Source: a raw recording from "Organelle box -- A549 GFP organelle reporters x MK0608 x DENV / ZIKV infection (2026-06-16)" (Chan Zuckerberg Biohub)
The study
Live human A549 lung adenocarcinoma cells carrying one GFP organelle marker and one mCherry virus reporter are filmed with or without dengue or Zika virus, and with MK-0608 (an inhibitor of viral genome replication) or its solvent DMSO.

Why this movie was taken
It is one of nine fields of well A6, uninfected with DMSO, the control for the Zika and drug wells with the same marker. Top left: GFP-G3BP1, a stress granule marker, as a maximum projection that may not span the whole cell depth. Top right: label-free phase, one plane. Bottom left: mCherry pAL17, a Zika translocation sensor; from general knowledge, such sensors sit on the endoplasmic reticulum and move to the nucleus when cut by viral protease. Bottom right: merge, GFP green, mCherry magenta. Spinning-disk confocal, 0.353 µm per pixel, 4 frames at 0, 6, 12 and 18 h after the first frame. Events between frames are unseen. Fluorescence is reduced in size and shown at gamma 0.7 with fixed contrast; bright parts can saturate. Bleaching, drift and focus are uncorrected. Fields may overlap and are not independent replicates.

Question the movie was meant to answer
Without virus or drug, how are G3BP1 and the sensor distributed, and do they or the cells change over 18 h?

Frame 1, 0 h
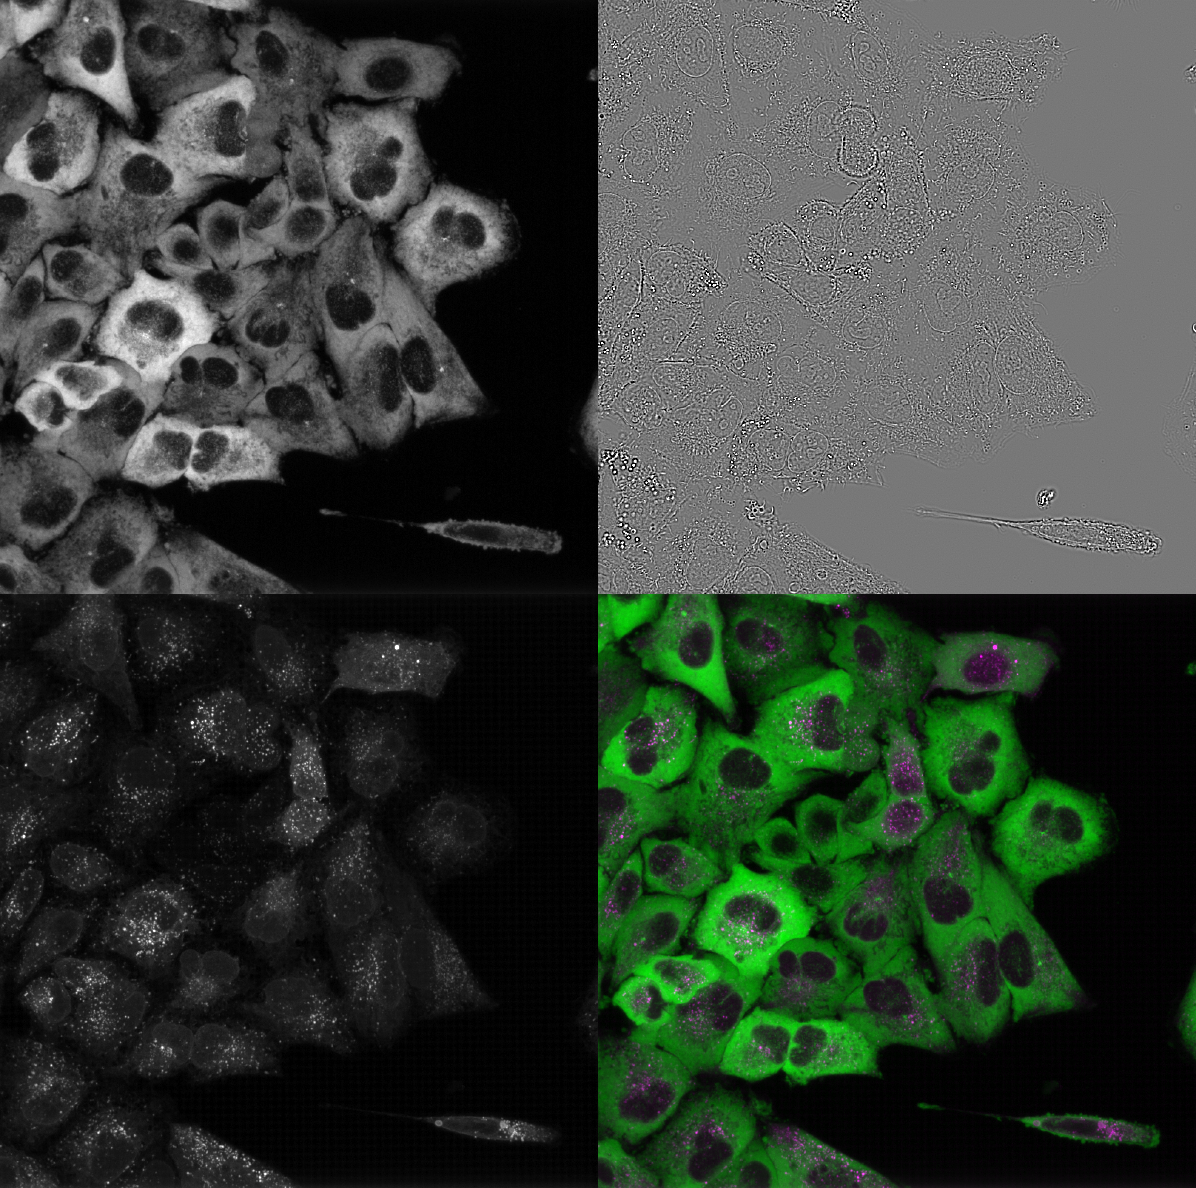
These A549 lung epithelial cells are at rest with respect to stress granules: G3BP1 is spread through the cytoplasm and kept out of the nuclei, which stand out as dark ovals. In other work, G3BP1 is an RNA-binding protein that, when translation stalls and untranslated mRNA builds up, condenses with it into bright cytoplasmic granules. Only a few small G3BP1 dots show here, too sparse to indicate a general stress response. Cells differ several-fold in G3BP1 brightness, probably reflecting expression level and cell thickness.

The Zika sensor should stay on endoplasmic reticulum until viral protease frees its mCherry to enter the nucleus. Without virus, most cells hold it as perinuclear dots over a faint haze, with dim nuclear rims in some. The dots may be lysosomes, where mCherry resists degradation, but no marker tests this. A few cells, notably one at the colony edge and a narrow pair inside, carry more diffuse sensor that overlaps the nucleus, so nuclear signal alone cannot prove cleavage.

The cells form a spread sheet bordering open space, several with lobed or paired nuclei, while one spindle-shaped cell with a long thin process lies apart. The next 18 h will show how much this baseline drifts without infection or drug.

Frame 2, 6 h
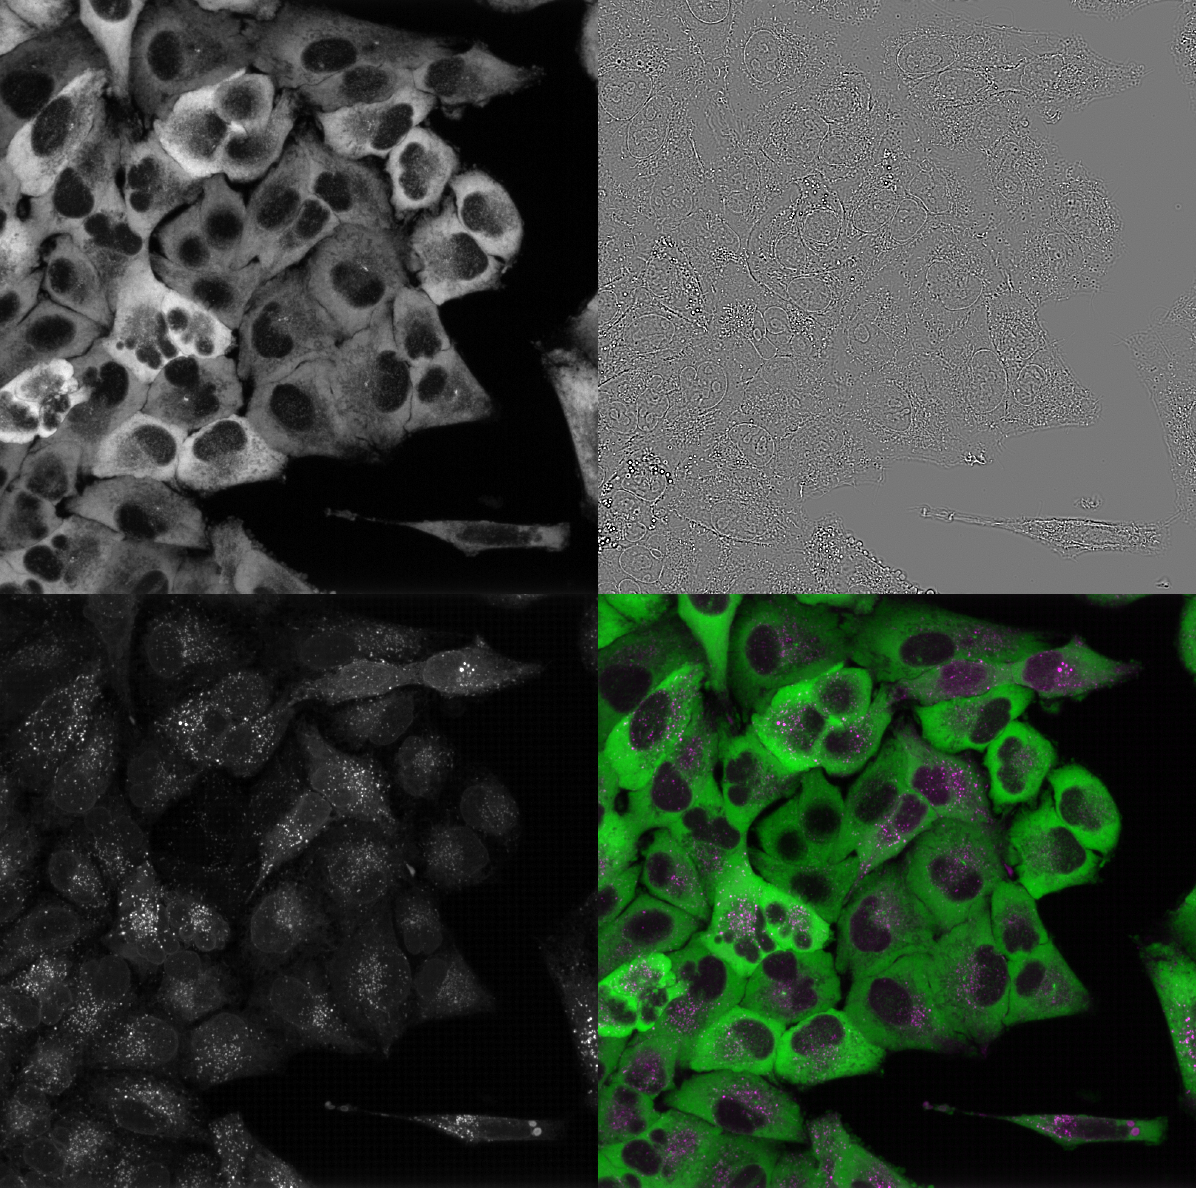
Without virus or drug, the cells keep proliferating and rearranging their sheet, with no sign of a general stress response. Several single cells of 0 h now have two smaller neighbours in their place, as at the lobed-nucleus cell on the free edge, which suggests division, although no mitosis was caught. A facing pair at the lower margin, probably young daughters at 0 h, now has rounder, better separated nuclei.

The edge cell with diffuse sensor is apparently now two such cells, and the narrow pair remains sensor-rich. Probably daughters inherit the parent's sensor level, so nuclear overlap follows lineage without infection. Elsewhere the sensor remains mostly in perinuclear dots.

G3BP1 stays diffuse, with only scattered dots. Where a strongly G3BP1-bright cell lay, two bright cells now contain many small G3BP1-excluding compartments, and a second bright pair at the colony's far side holds similar ones. The sensor outlines many of them with the same thin rim it forms around ordinary nuclei. Such rims favour nuclear fragments, probably from faulty chromosome segregation, over vacuoles; without a DNA marker this is not proved.

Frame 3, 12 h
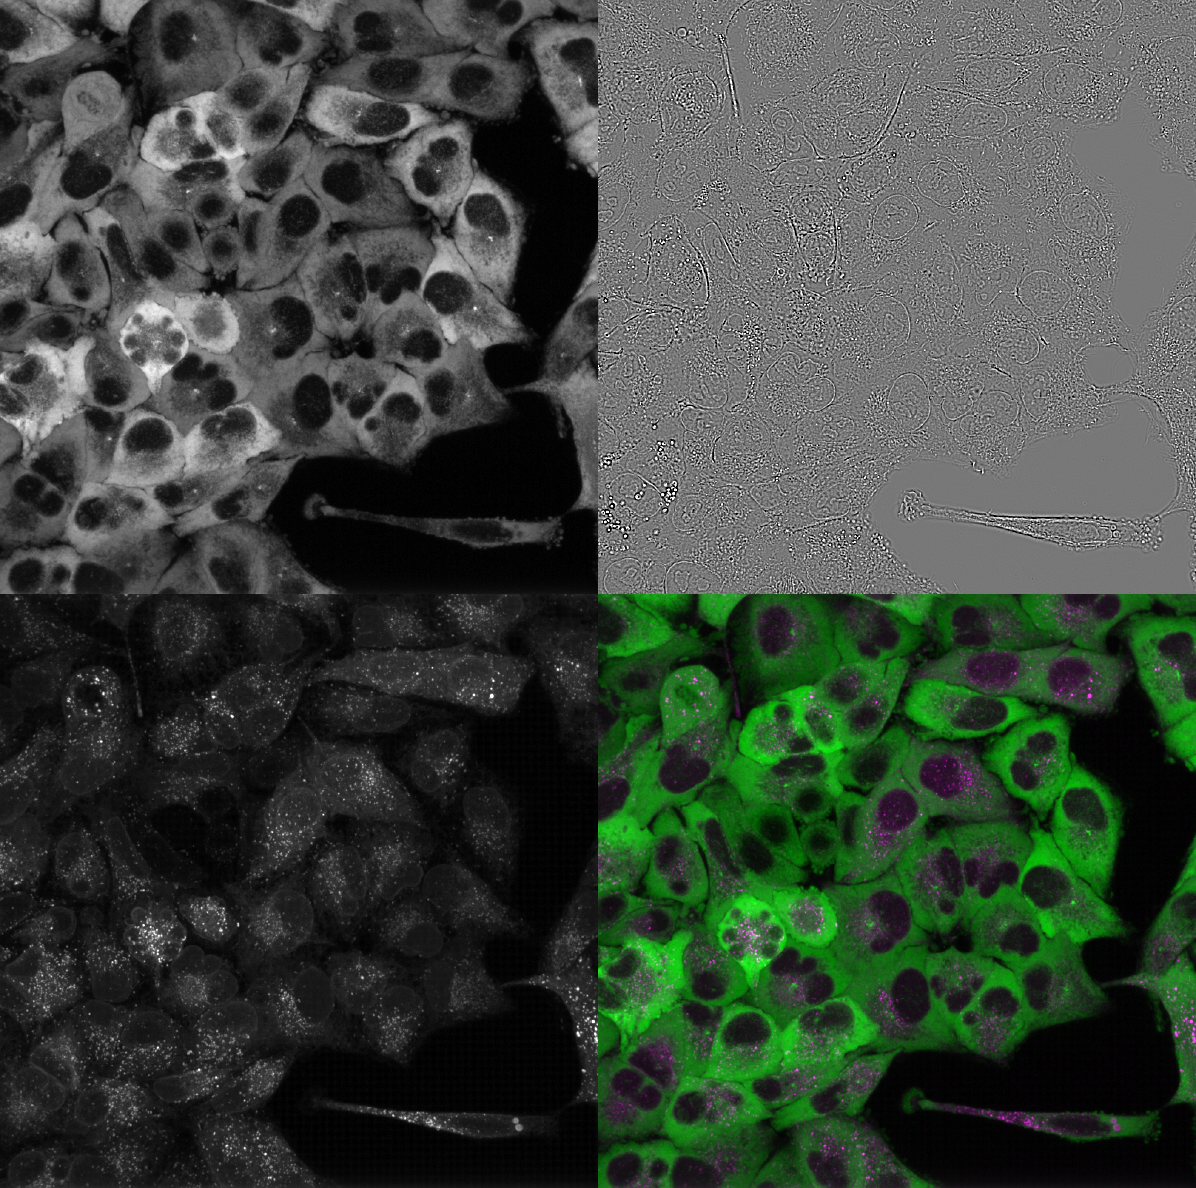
The uninfected sheet is still proliferating and closing its open space, and this frame probably catches a division. A cell near the upper-left margin has rounded up. G3BP1 fills it except for a faint central oval and the sensor dots ring a dark centre, as expected if the nuclear envelope has broken down around condensed chromosomes.

Inside the colony, where two cells had large single nuclei, pairs of smaller cells now have lobed or fragmented nuclei. Faulty segregation or nuclear reassembly after mitosis could explain this, but no mitosis was seen there. One strongly G3BP1-bright cell has rounded, its compartments forming a rosette around clustered sensor dots. Sensor rims still outline compartments, again favouring nuclear fragments. Its round neighbour lacks a sharp nucleus, but its sensor dots lie over the centre instead of ringing a cleared one. It is therefore less likely to be mitotic than a rounded cell whose nucleus is blurred by overlying cytoplasm, or an ailing one.

Both sensor-rich pairs keep their diffuse signal over the nuclei, at roughly the cytoplasmic level, so the sensor is not concentrating there. The formerly narrow pair has spread, so this is a lasting cell property without virus. Edge cells have flattened outward, and a cell across the gap now reaches the sheet with a thin process. G3BP1 still shows only sparse dots.

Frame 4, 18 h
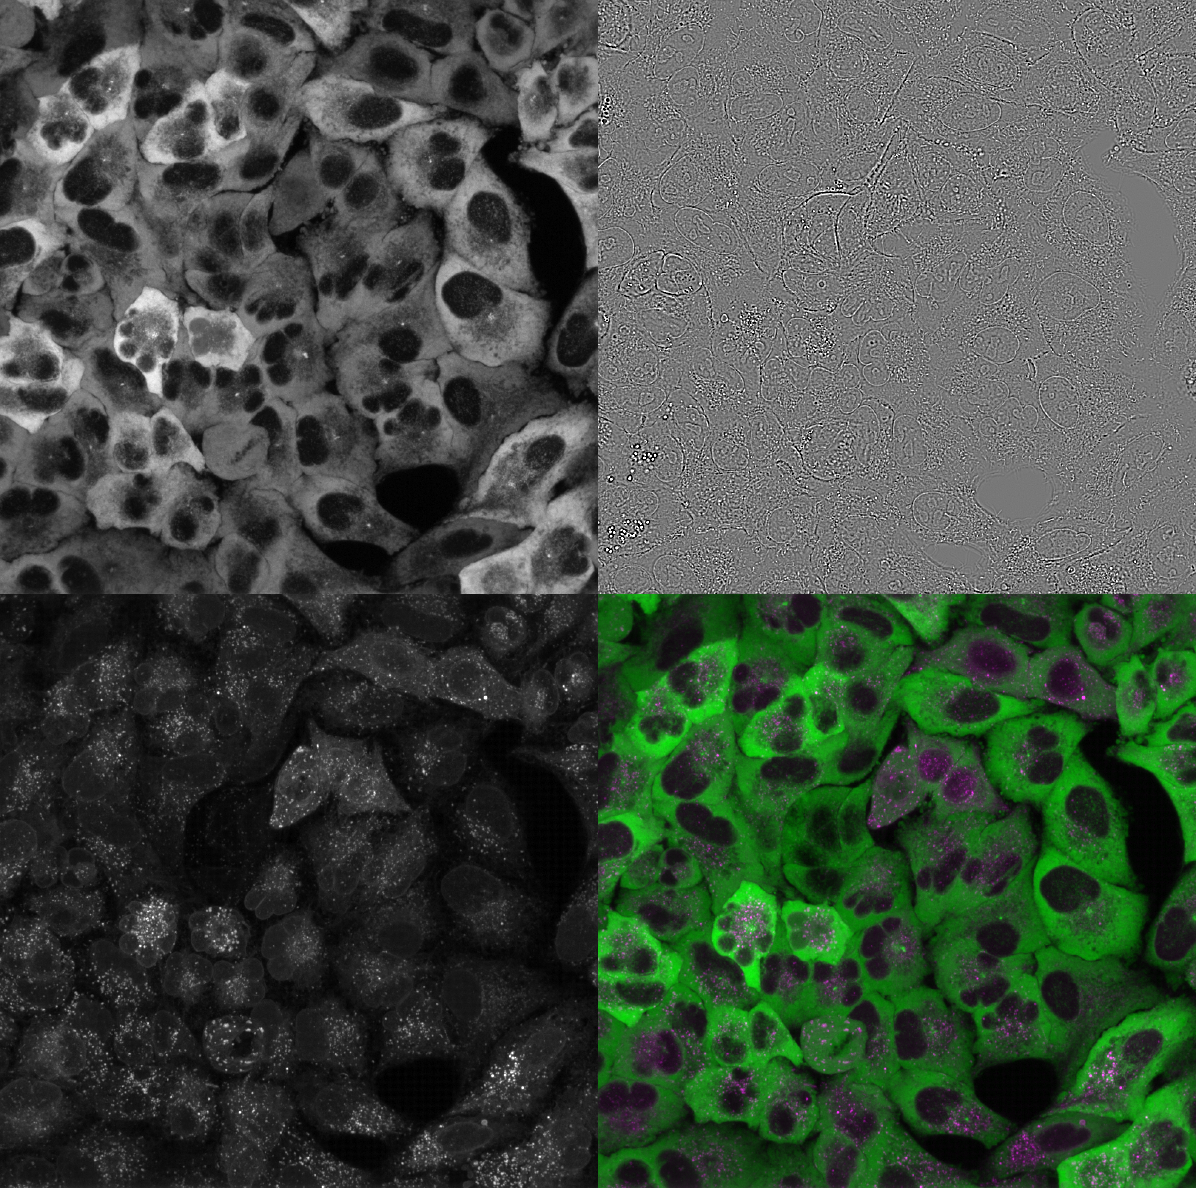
The uninfected cells have grown and spread into a nearly continuous sheet, joined by cells from the far side of the gap. Only a crescent-shaped gap and two smaller holes remain wide open, with narrow clefts elsewhere. The isolated spindle cell is probably now wedged among its neighbours, where a dark spindle cell still carries a large round sensor body. Division continues: a rounded cell low in the colony has G3BP1 throughout except for a dark bar, probably its metaphase plate, while sensor dots surround a dark centre. The cell rounded at 12 h is apparently replaced by two cells with lobed nuclei.

Lobed nuclei were already common at 0 h, but nuclei in three or more parts are now much more frequent, some where a large single nucleus lay. This is consistent with recurrent mitotic error. The rosette cell has become angular but keeps its compartments, and its neighbour now shows a pale lobed nucleus, so neither was simply dying.

In the inner sensor-rich group, one cell region has two smaller nuclei that both overlap sensor, from completed or failed division. The adjoining cell barely excludes G3BP1 from its centre, yet the sensor still outlines an oval there. Its nucleus may be leaky or hidden under cytoplasm. Elsewhere the sensor stays mostly punctate and G3BP1 diffuse with sparse dots. Thus growth and nuclear shape drift over 18 h, without a general stress-granule response or sheet-wide nuclear sensor shift.

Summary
Uninfected A549 cells kept G3BP1 dispersed and most of their Zika sensor uncleaved in appearance while they proliferated. G3BP1 would be expected to condense with stalled mRNA into stress granules. At all four times it filled the cytoplasm, spared most interphase nuclei and formed only sparse dots. The sensor stayed mainly in perinuclear dots, possibly lysosomes, over a faint haze with some nuclear rims. At 0 h the cells formed a sheet beside open space, many already with lobed nuclei. By 6 h several single cells had apparently become pairs, and some bright cells held many G3BP1-free compartments outlined by sensor rims, probably nuclear fragments. At 12 h a rounded cell was probably in mitosis, edge cells had spread, and one compartment-filled cell had rounded into a rosette. By 18 h another cell showed a probable metaphase plate, the sheet was nearly closed, and nuclei in three or more parts were more common. Some of these changes probably reflect division errors. Two sensor-rich groups kept diffuse signal over their nuclei throughout, probably by inheritance.

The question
The movie answers partly. All four frames show diffuse cytoplasmic G3BP1 with few dots, and a mostly punctate perinuclear sensor, with no general stress-granule response or sheet-wide nuclear shift. Detected G3BP1 spots per cell-covered area stayed flat, whereas in one Zika-infected DMSO field of the same set they rose about 2.5-fold by 18 h and the sensor filled most nuclei. Here cells covered about 65%, 72%, 81% and 94% of the field at 0, 6, 12 and 18 h, through division, spreading and probably arrivals from outside. Nuclear shape drifts too, most clearly at 12 and 18 h. The sensor-rich cells show nuclear overlap without virus, but mostly near the cytoplasmic level, so a nucleus clearly brighter than its cytoplasm is the better sign of cleavage. Brief granules between frames would be missed, and projection may blur nuclear and overlying signal. Neither marker faded markedly over the cells, but thickness and focus limit finer intensity comparisons. One field without an untreated well cannot show whether DMSO affects the cells.

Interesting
1. Nuclei in three or more parts become more common, and a rosette of compartments persists from 12 to 18 h. This could mean recurrent segregation error, perhaps from light exposure, DMSO or the engineered line. Lobed nuclei at 0 h, here and in other wells, suggest the tendency predates filming. Sensor rims around the compartments, and cleaved sensor filling similar lobes in infected cells, make me fairly confident they are nuclear, but not of the cause. A DNA and lamin label, minute-scale imaging and unilluminated or parental controls would test it.

2. Sensor-rich cells lie near a small group with almost no sensor, and both patterns seem to persist from 0 to 18 h. Expression may be inherited through division. I am moderately sure; cell identity across 6 h gaps is inferred. Tracking and sorted clones would test it, and blotting sensor-rich cells would show whether free mCherry or uncleaved sensor overlaps nuclei.

3. Sensor dots surround a dark centre in the rounded cells at 12 and 18 h. The spindle and chromosomes may exclude these organelles, helping share them between daughters. I am confident of the exclusion, but less so of its role. LysoTracker and tubulin labels, followed through division, would test it.

